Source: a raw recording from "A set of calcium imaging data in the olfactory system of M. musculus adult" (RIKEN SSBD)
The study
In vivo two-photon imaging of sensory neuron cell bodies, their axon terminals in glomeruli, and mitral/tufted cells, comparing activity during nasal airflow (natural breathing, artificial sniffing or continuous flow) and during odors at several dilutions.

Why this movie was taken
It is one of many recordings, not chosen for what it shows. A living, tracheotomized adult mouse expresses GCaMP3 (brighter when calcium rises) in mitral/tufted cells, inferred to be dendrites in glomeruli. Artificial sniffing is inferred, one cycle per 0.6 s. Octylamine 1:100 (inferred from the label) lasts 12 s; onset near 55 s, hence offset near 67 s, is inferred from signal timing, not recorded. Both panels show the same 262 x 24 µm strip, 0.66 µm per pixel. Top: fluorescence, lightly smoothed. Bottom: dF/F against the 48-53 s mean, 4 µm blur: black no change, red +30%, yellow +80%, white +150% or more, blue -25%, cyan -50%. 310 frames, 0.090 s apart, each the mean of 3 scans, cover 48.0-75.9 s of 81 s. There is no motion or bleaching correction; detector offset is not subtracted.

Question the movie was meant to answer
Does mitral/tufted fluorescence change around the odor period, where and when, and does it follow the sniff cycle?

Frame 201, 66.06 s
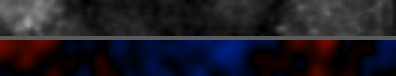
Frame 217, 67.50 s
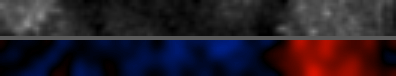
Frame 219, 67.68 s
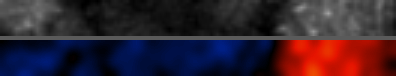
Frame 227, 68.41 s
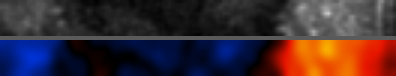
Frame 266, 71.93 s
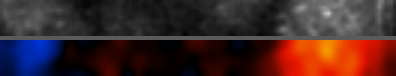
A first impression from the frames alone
A glomerulus that lost its response during odor re-ignites after the inferred offset. Seen: far tufts peak near 118-125% above rest, fall to about 2% cycle average by 66 s while the brightest glomerulus still answers each sniff, then turn up at about 67.0 s, just as the other glomerulus drops. They reach about 65% at 69.6 s and are still up at the end, so the second response outlasts the inferred offset by about 9 s. Notes report the same in three repeats. Inference: simple receptor adaptation or lingering odor does not by itself explain a low at the end of odor followed by a rise during washout. One unifying idea is that octylamine 1:100 is too strong for sensitive sensory neurons feeding this glomerulus. They would depolarize until they stop spiking or releasing (depolarization block), and recover as concentration falls back through their working range. Removal of presynaptic or postsynaptic inhibition, or an intrinsic rebound of tufts, would look similar.

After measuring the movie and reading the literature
Odor-silenced glomerulus switches back on when odor ends
In one field of one mouse's smell center, in 4 of 4 repeats, a relay station responds strongly to octylamine, fades nearly to rest during the 12-second exposure, and becomes active again for over 8 seconds at about the time the odor should stop, while its neighbor falls quiet; the cause is untested.

The cause cannot be tested here: there is no sensory-axon imaging, dilution series, blank, drug or odor trace. The event itself is solid, but within one field of one animal.

In 4 of 4 trials, two responding glomeruli part ways. The left one adapts and keeps answering sniffs until about 67 s, then drops below rest. The right one responds strongly, fades nearly to rest, and turns on again. In the main movie its decoded cycle mean goes from +1% at 66.87 s to +61% at 69.58 s and is still +22% at the end. The separately decoded gray panel agrees. All 24 sub-blocks rise, and single frames before and during the rebound do not overlap, so averaging or blur did not make it. It keeps the spatial pattern of the first response, without material displacement. Half-rise comes 12.47-12.52 s after the glomerulus's own onset, so it is locked to the stimulus; offset at 12 s is inferred.

Sniff timing gives further clues. Before odor this glomerulus barely follows airflow. During odor its ripple slips later in 4 of 4, from 84-93 to 171-188 degrees after the airflow-locked middle region. From 69 s, ripple of 8-12% is present, which suggests that sniff-locked input, perhaps residual odor, still reaches it. I favour fading and recovery of sensory input, at about 40%.

Several results go against that or against depolarization block in particular. Phase does not retrace on washout but ends at 221-237 degrees in 4 of 4. Fractional ripple is smallest early in the rebound (2.3-4.2%), so the return is at first mostly tonic. There is no second peak within a sniff. The phase slide is equally explained by longer latency from weakened drive.

Release from inhibition is almost as likely, at 33%. The middle region moves from -15 to -21% to +18 to +23% in 4 of 4, and the left glomerulus fits as falling first in 3 of 4, although the order is not secure. The left glomerulus's failure to rebound and the small, late middle overshoot count against it. A valve-related delivery effect is not excluded; the left glomerulus gives no second response.

Nearest opened work is PMC3578271, offset responses in single mouse juxtaglomerular neurons; locust receptor neurons also have an offset motif (PMC9925048). What I did not find in print is a whole mitral/tufted glomerulus that responds, fades in odor and re-ignites at offset. The search was limited and the source paper could not be read, so it may plot this itself.

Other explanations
Release from inhibition (lateral, or presynaptic GABA), about 33%. For: the middle region goes from -15 to -21% at 66-67 s to +18 to +23% at 73-75 s in 4 of 4, so suppression lifts and overshoots elsewhere too; the left fall fits as earlier than the right rise in 3 of 4; the tonic start of the rebound needs no odor. Against: left glomerulus stays at -22 to -28% instead of rebounding; middle overshoot is far smaller and peaks later. Untested: no blockers.
Intrinsic or network rebound of tufts without odor, about 12%. For: tonic start. Against: over 8 s long, with later sniff ripple of 8-12% against 0.1-2.3% at rest; a depolarized tuft could amplify weak airflow input.
Delivery effect (residual pulse, flow change at valve closing, retronasal odor), about 10%. For: no stimulus trace; lock to 12.5 s suits a valve event. Against: left co-responder shows no second response; middle-region airflow ripple continues.
Motion, focus, bleaching, spill or display artefact, about 5%. Against: opposite signs in the same frames, small shifts, two panels agree, 24 of 24 sub-blocks.

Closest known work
Nearest opened: PMC3578271 (passages), mouse juxtaglomerular neurons with offset responses verified by changing odor duration. Same: calcium rise at odor end in the mouse bulb. Different: single interneurons, 2-s pulses. Left as new: a whole mitral/tufted glomerulus that responds, fades in odor, and responds again at offset, plus its sniff-phase slide.
PMC8059884 (opened, passages): glutamate onto mitral/tufted cells can adapt, facilitate, be suppressed or be biphasic and matches postsynaptic calcium, little support for lateral suppression there. No silence-then-offset rebound in passages read.
PMC9925048 (opened, passages): locust receptor neurons with an offset motif; inhibited, not excited, during odor.
PMC6045664 (opened, passages): proposes sodium-channel inactivation limiting mouse receptor-neuron firing at strong odor; no rebound in passages read.
PMC3610170 (opened, passages): apparent offset responses from sniff bursts in awake mice; here the 1.667 Hz rhythm continues.
PMC4585128 (opened, passages): prolonged odor reduces peripheral input. PMC5517565 (opened, passages): input/output by concentration; no rebound in passages read. PMC8474650, PMC5719977 (opened): no match for offset or rebound. PMC6175855 (opened, passages): not relevant.
From memory, unopened: Tadres et al. (fly larva depolarization block), Lecoq et al. (peripheral adaptation); not found in checks.

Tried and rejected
Lateral motion; saturation and repeated frames; bleaching (wrong sign); colour-map artefact (gray panel agrees); smoothing or cycle averaging (single frames do not overlap); local hot spot (24 of 24 sub-blocks); chance event (12.47-12.52 s lock); sniff-rate change; bleed-through as cause of the phase slide. Two peaks per sniff as direct sign of block: not seen, though GCaMP3 may be too slow. Not resolved: which glomerulus changes first. Phase at 67.2-69.6 s is unreliable: 195, 240, 160, 212 deg, with ripple near residual size in the main movie; movie 8 then moves back from 240 to 202 before ending at 228. Positive control: the ripple measurement finds 13.6% in the middle region before odor.

